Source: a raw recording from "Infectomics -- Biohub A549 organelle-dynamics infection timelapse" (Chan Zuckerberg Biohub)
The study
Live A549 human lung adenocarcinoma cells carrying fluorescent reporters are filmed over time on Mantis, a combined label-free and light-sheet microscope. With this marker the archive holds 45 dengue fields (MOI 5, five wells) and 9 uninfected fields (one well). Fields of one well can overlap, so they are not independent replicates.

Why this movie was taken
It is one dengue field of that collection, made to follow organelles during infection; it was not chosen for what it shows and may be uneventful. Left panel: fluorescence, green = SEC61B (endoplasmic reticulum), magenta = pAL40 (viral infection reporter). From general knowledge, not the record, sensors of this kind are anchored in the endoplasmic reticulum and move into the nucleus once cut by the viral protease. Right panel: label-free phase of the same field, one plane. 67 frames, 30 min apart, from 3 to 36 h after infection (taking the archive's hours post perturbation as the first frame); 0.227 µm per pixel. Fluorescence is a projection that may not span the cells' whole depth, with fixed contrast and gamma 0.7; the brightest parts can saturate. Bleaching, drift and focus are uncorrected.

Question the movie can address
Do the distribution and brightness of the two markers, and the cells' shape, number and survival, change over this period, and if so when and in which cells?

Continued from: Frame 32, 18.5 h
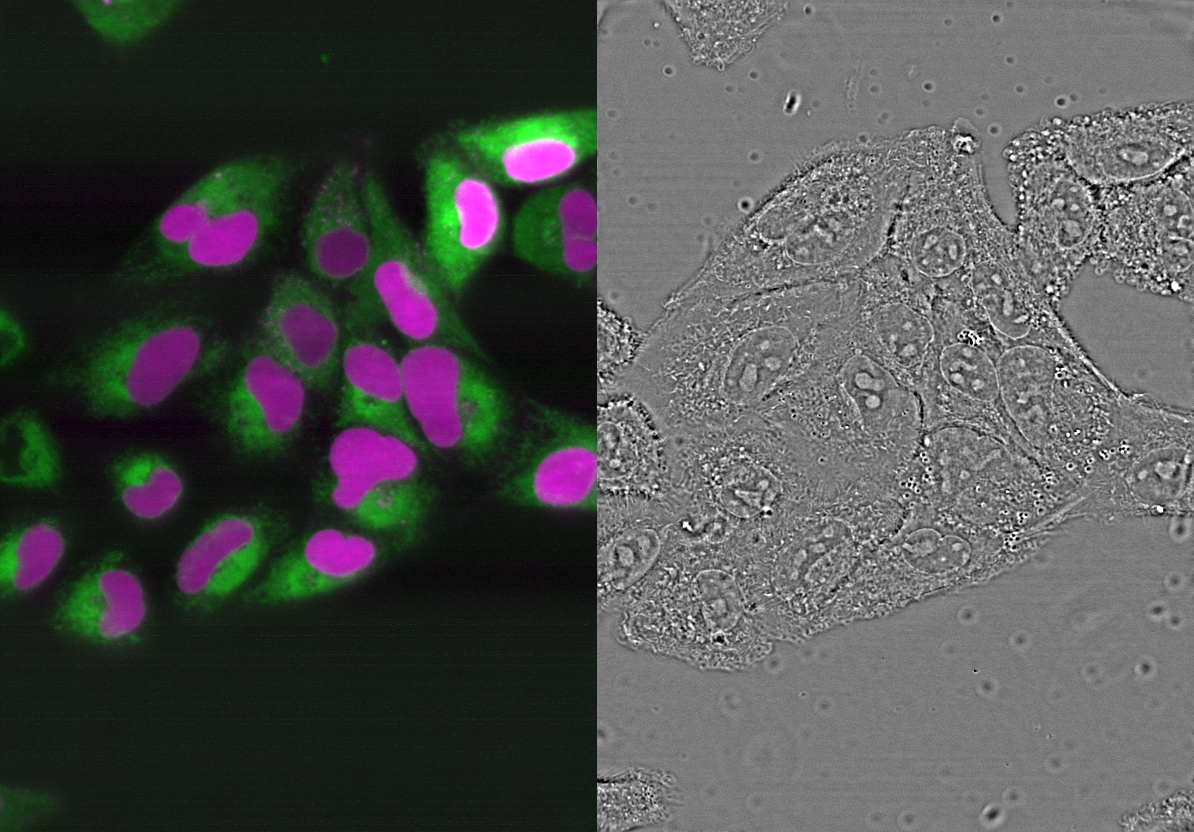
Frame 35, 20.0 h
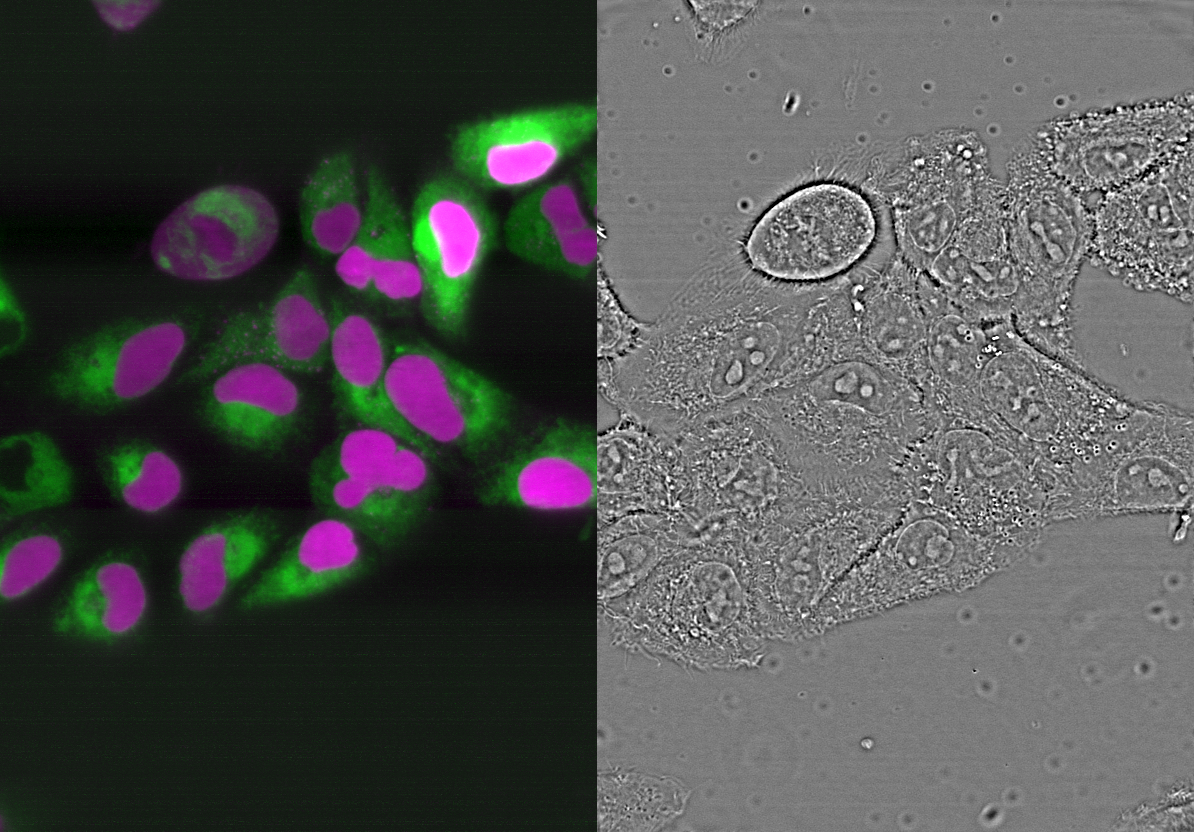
The top cell, whose nucleus carried the lasting bulge, is probably entering mitosis. It is spread with both nuclear lobes full of pAL40 through 19.5 h, but by 20.0 h it has rounded onto retraction fibres, the reporter fills the cell and SEC61B surrounds an irregular ER-poor patch. This abrupt release matches earlier envelope breakdown, with chromosomes probably excluding the ER. Neither the bulge nor reporter activation barred entry, but whether it segregates its chromosomes normally is unknown, and early death is still possible until daughters appear. A cell at the top edge has also contracted onto fibres with diffuse reporter, perhaps another mitosis, though it is mostly out of view.

Elsewhere, the upper-right neighbour of the dim cells reshapes its nucleus from elongated to two-lobed without losing reporter, so its envelope is deforming rather than opening. SEC61B stays gathered beside several indented nuclei, without clear progression. Both delayed daughters keep brightening at a similar pace: the upper one is still the dimmest reporter-carrying nucleus, while the lower has caught up with the palest left-side cell. No death is confirmed.

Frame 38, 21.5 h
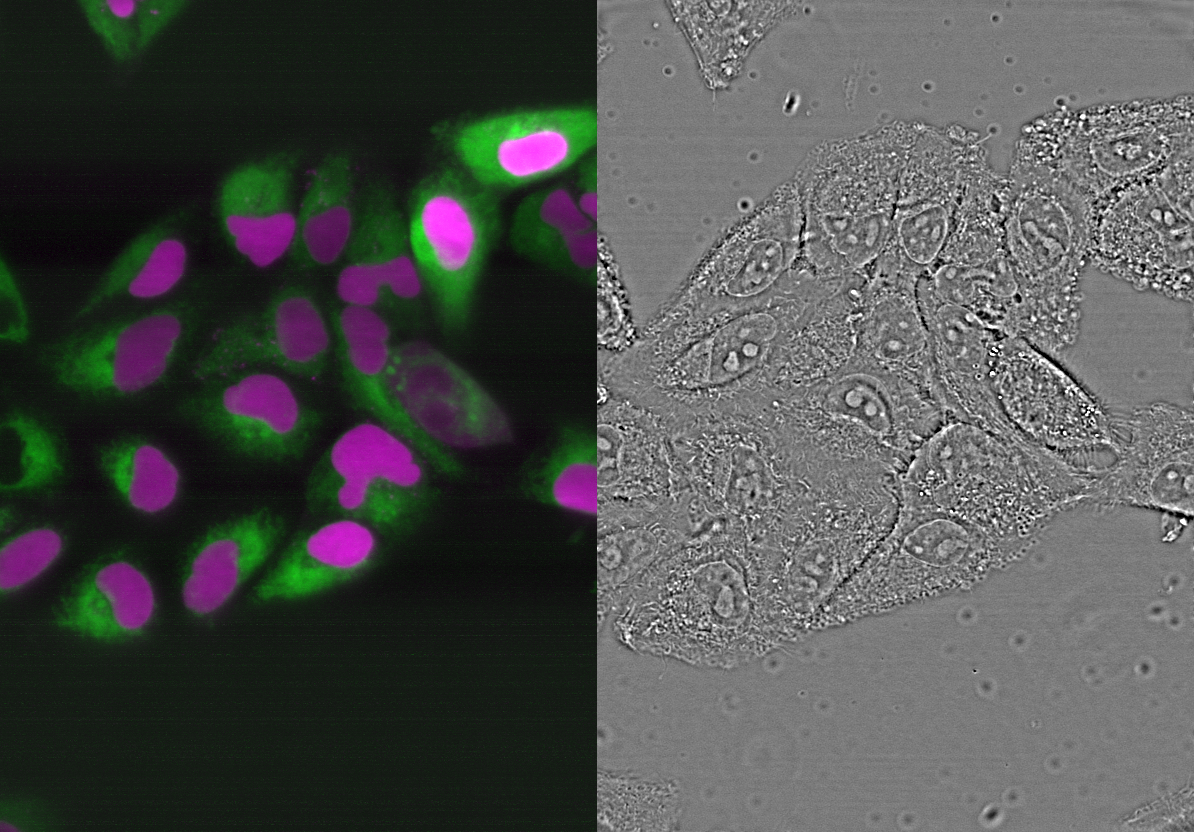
The top cell completes mitosis despite its earlier nuclear bulge: by 20.5 h it has two daughters, each already concentrating pAL40 in a small nucleus. Both have flattened by 21.5 h without an obvious separate nuclear fragment, although a small segregation error would be invisible here. The right-hand daughter shows SEC61B massed beside a flattened nuclear face by 21.0 h, within an hour of division. This weakens one-sided ER as evidence of viral remodelling, since post-mitotic spreading can produce it this quickly. The top-edge cell was dividing too: two cells with diffuse reporter lie there at 20.5 h.

The folded-nucleus cell, the first to activate its reporter and now carrying a large oval nucleus right of the island's centre, is probably the next to divide. Its nucleus is full at 21.0 h, but by 21.5 h pAL40 has spread through the cell as it narrows, leaving ER-poor zones between SEC61B strands. Envelope breakdown fits best; early death remains possible until daughters appear. Some fourteen hours of sensor cleavage have therefore not stopped it cycling.

The two-lobed nucleus bends into a saddle yet retains its reporter. The whole field dims at 21.5 h, an imaging effect, but relative levels hold: the upper delayed daughter is still among the dimmest nuclei, and the lower one matches the palest left-side cell. No death is confirmed.

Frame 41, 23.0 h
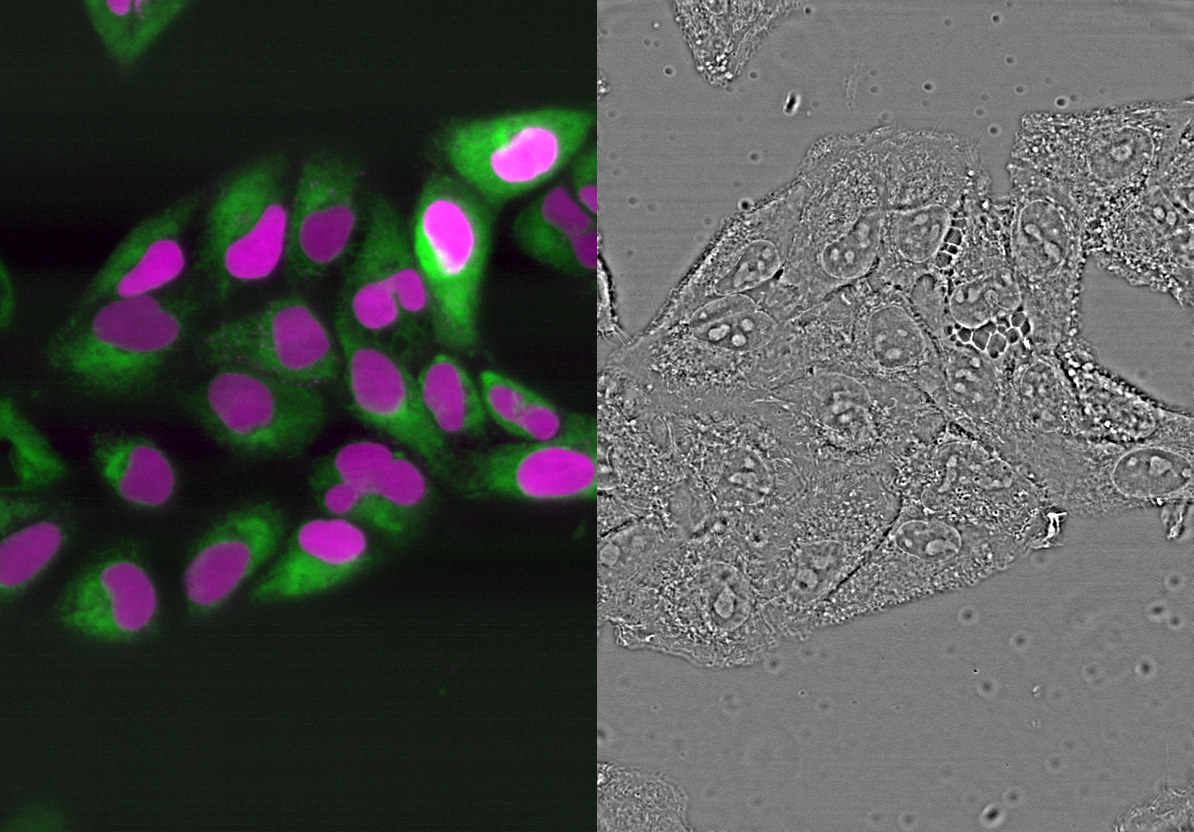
The large-oval-nucleus cell right of centre completes mitosis. It rounds up by 22.0 h, with coarse SEC61B clumps around an ER-poor chromosome zone, and splits by 22.5 h while pAL40 is still diffuse. By 23.0 h both daughters are flattening with reporter-filled nuclei, so cut, soluble sensor has probably been re-imported within half an hour. The right daughter's nucleus is constricted into two lobes; incomplete reassembly or a segregation error could explain that.

Around the cell with the two-lobed nucleus, a honeycomb of large clear compartments appears by 22.0 h and enlarges by 23.0 h. Below its nucleus, thin SEC61B strands run between dark holes, favouring cytoplasmic vacuoles. Their position along cell borders also allows fluid-filled gaps as neighbours pull apart. Infection stress is possible, but a single cell cannot establish it, and its nucleus stays intact.

The central delayed daughter no longer stands out as dim, consistent with continued slow cleavage. No cell visibly dies.

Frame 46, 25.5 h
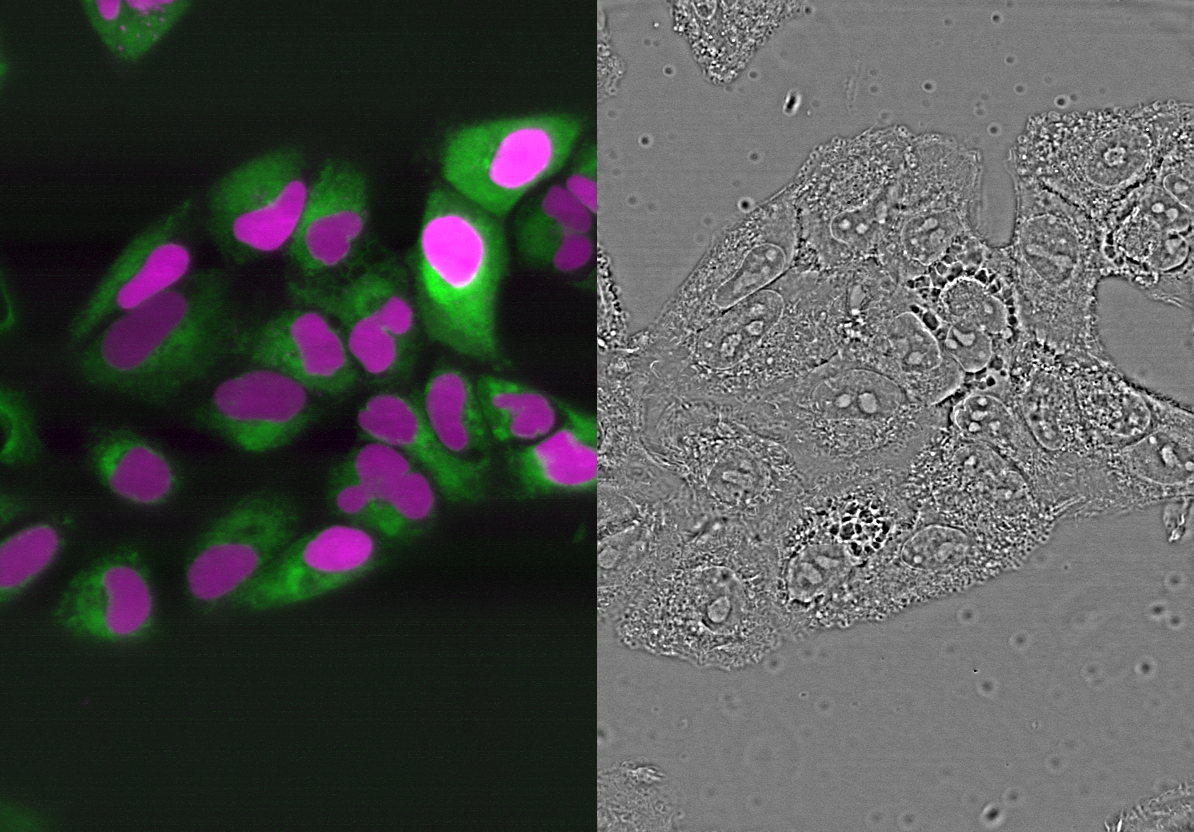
Cytoplasmic vacuolation now affects at least two more cells. At the right edge, a reporter-positive cell gains a ring of clear compartments around its SEC61B-rich zone at about 24.5 h, still present at 25.5 h. At the island's lower centre, another develops a cluster of large clear compartments beside its nucleus by 25.0 h, and they are more prominent by 25.5 h. These lie within the cell body rather than along a border, favouring vacuoles over gaps between cells. Swollen ER, macropinosomes or endolysosomes could form them; SEC61B does not clearly mark their membranes. In other work, the related Zika virus induces extensive ER-derived vacuoles (PMC6971992). Honeycombs like these were not found in the uninfected fields examined at 23-36 h, only isolated droplets, but appear in infected fields of two other wells, so infection is a plausible trigger, although cell stress could also contribute and most reporter-positive cells here lack them.

The two-lobed cell's honeycomb changes shape but persists for over two hours while the cell moves inward. Its nucleus retains pAL40, so its envelope has not lost its barrier.

The recently divided pair right of centre gains coarse SEC61B clumps from about 24.5 h, either local ER remodelling or crowded membrane after division. No cell clearly divides or dies in this interval.

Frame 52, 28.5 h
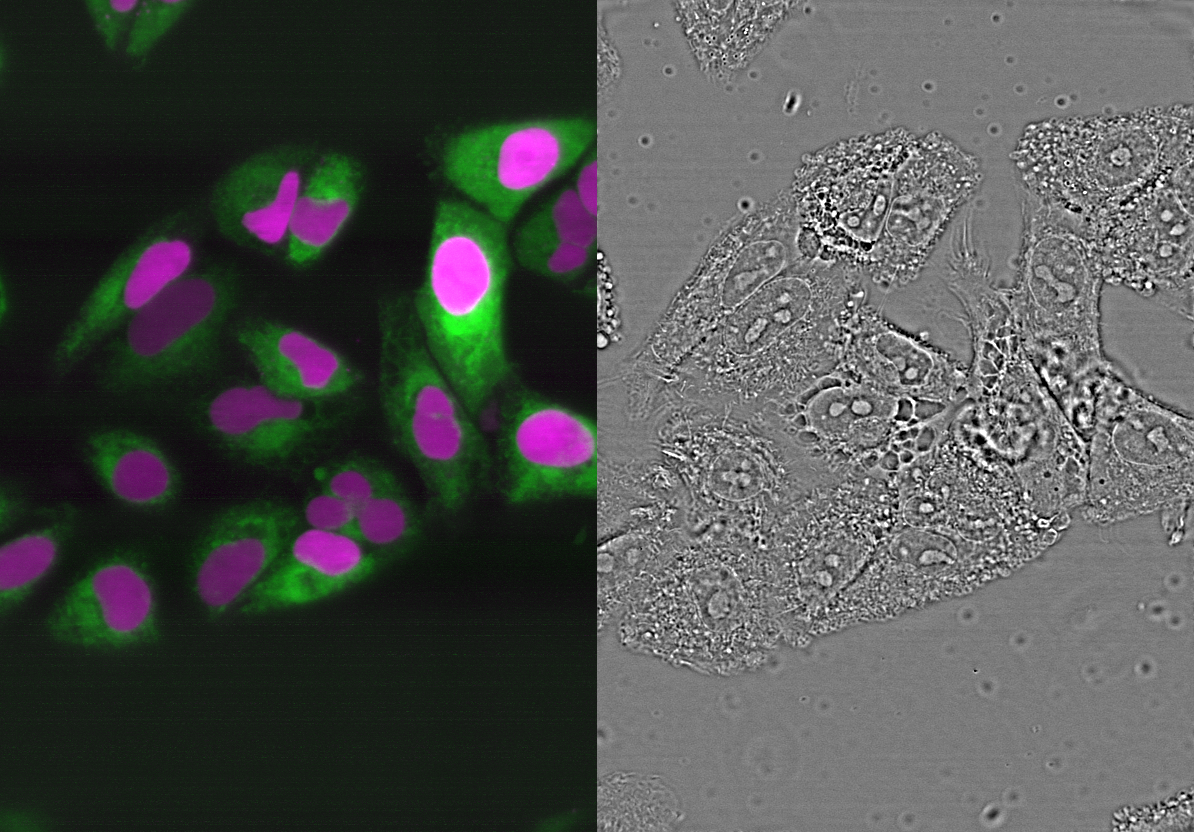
Cell death has now begun: three neighbouring reporter-positive cells right of centre break down within about 1.5 h, most likely by apoptosis. The first loses its nucleus and becomes a cluster of blebs by 26.0 h. The second, already holding SEC61B globules, shows a fragmenting nucleus by 26.5 h and only remnants by 27.0 h, when a third becomes a grape-like cluster of SEC61B-filled blebs. Bodies and debris remain at 28.5 h. The first two are the pair born at 22.5 h to the folded-nucleus cell, the first to activate its reporter, so long protease exposure or a faulty mitosis could have primed them, and their coarse ER clumps may have been an early sign of stress. The third is a daughter of the top cell's 6.0 h division, and its sister is the two-lobed, vacuolated cell, which survives; signals from dying neighbours are another possible trigger.

Vacuolation is not a simple step to death. The right-edge cell's ring has largely gone by 26.0 h and the lower-centre cell's vacuoles shrink from 27.5 h and disappear by 28.5 h, while new ones appear in a central cell and a top cell. SEC61B strands outline the two-lobed cell's honeycomb as it migrates toward the dying cells, supporting cytoplasmic vacuoles; its nuclear reporter is retained. The three-lobed nucleus below separates further into rounded, pAL40-positive bodies.

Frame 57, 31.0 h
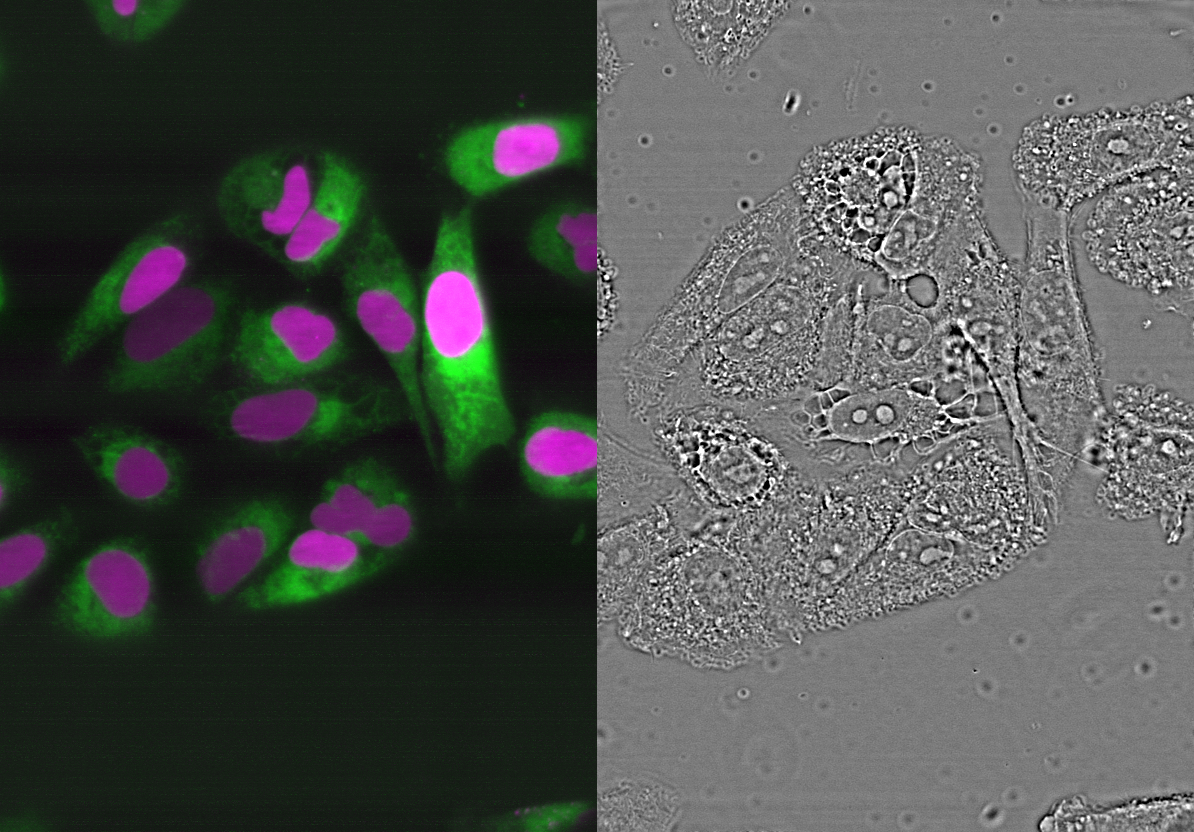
Vacuolation is now the main change: ER-based cytoplasm is being displaced in more reporter-positive cells, but no new cell breaks down. In the top pair, the left cell's compartments swell from about 30.0 h, appearing as dark holes in SEC61B by 31.0 h. A left-side cell gains a ring of vacuoles around its nucleus from 29.5 h. The central vacuolated cell stretches SEC61B into thin strands while a compact SEC61B mass forms beside its nucleus by 30.0 h. Dengue's convoluted membranes could look like this, but ER crowded aside by vacuoles would too.

Survivors also fill space. The cell that carried the honeycomb elongates and moves upward, nearly closing the gap beside the central cells; its honeycomb fades and its constricted nucleus becomes oval, so its vacuolation is probably reversible too. The three-lobed nucleus draws its bodies back together and keeps pAL40, favouring a lobulated or multinucleate state over the apoptotic fragmentation its separation might have suggested. Apoptotic debris persists but shrinks, perhaps by dispersal or engulfment.

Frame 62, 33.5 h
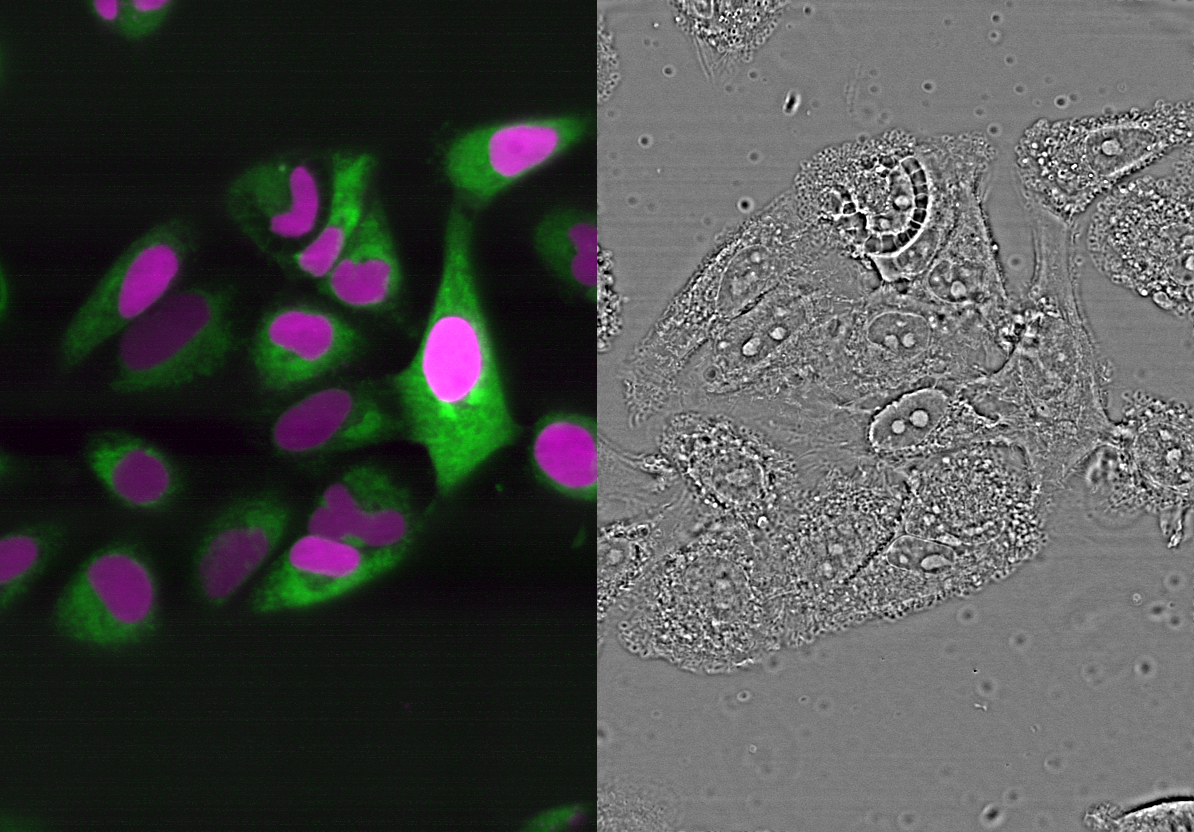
Vacuolation is now resolving in several cells, which argues that it is a reversible stress state rather than a commitment to death. The central cell's honeycomb recedes and is nearly gone by 33.5 h, yet its compact SEC61B mass stays beside the nucleus. Since displacing vacuoles no longer explain that mass, local ER remodelling gains some support. The left-side cell's perinuclear ring also fades, and the dim-nucleus cell gains peripheral vacuoles around 31.5-32.5 h, keeps a few at 33.0 h and has lost them by 33.5 h. The top-left cell is the exception: its compartments persist, ending as an arc along its crescent-shaped nucleus, probably bent by their pressure or by crowding.

Motility also remains intact. The elongated former honeycomb cell retracts its long tail within half an hour, by 31.5 h, and packs against the top pair, where its nucleus becomes notched again but keeps pAL40. The bright neighbour then broadens into the vacated space and reaches toward adjacent cells. The three-lobed nucleus holds its reporter, and no cell visibly dies.

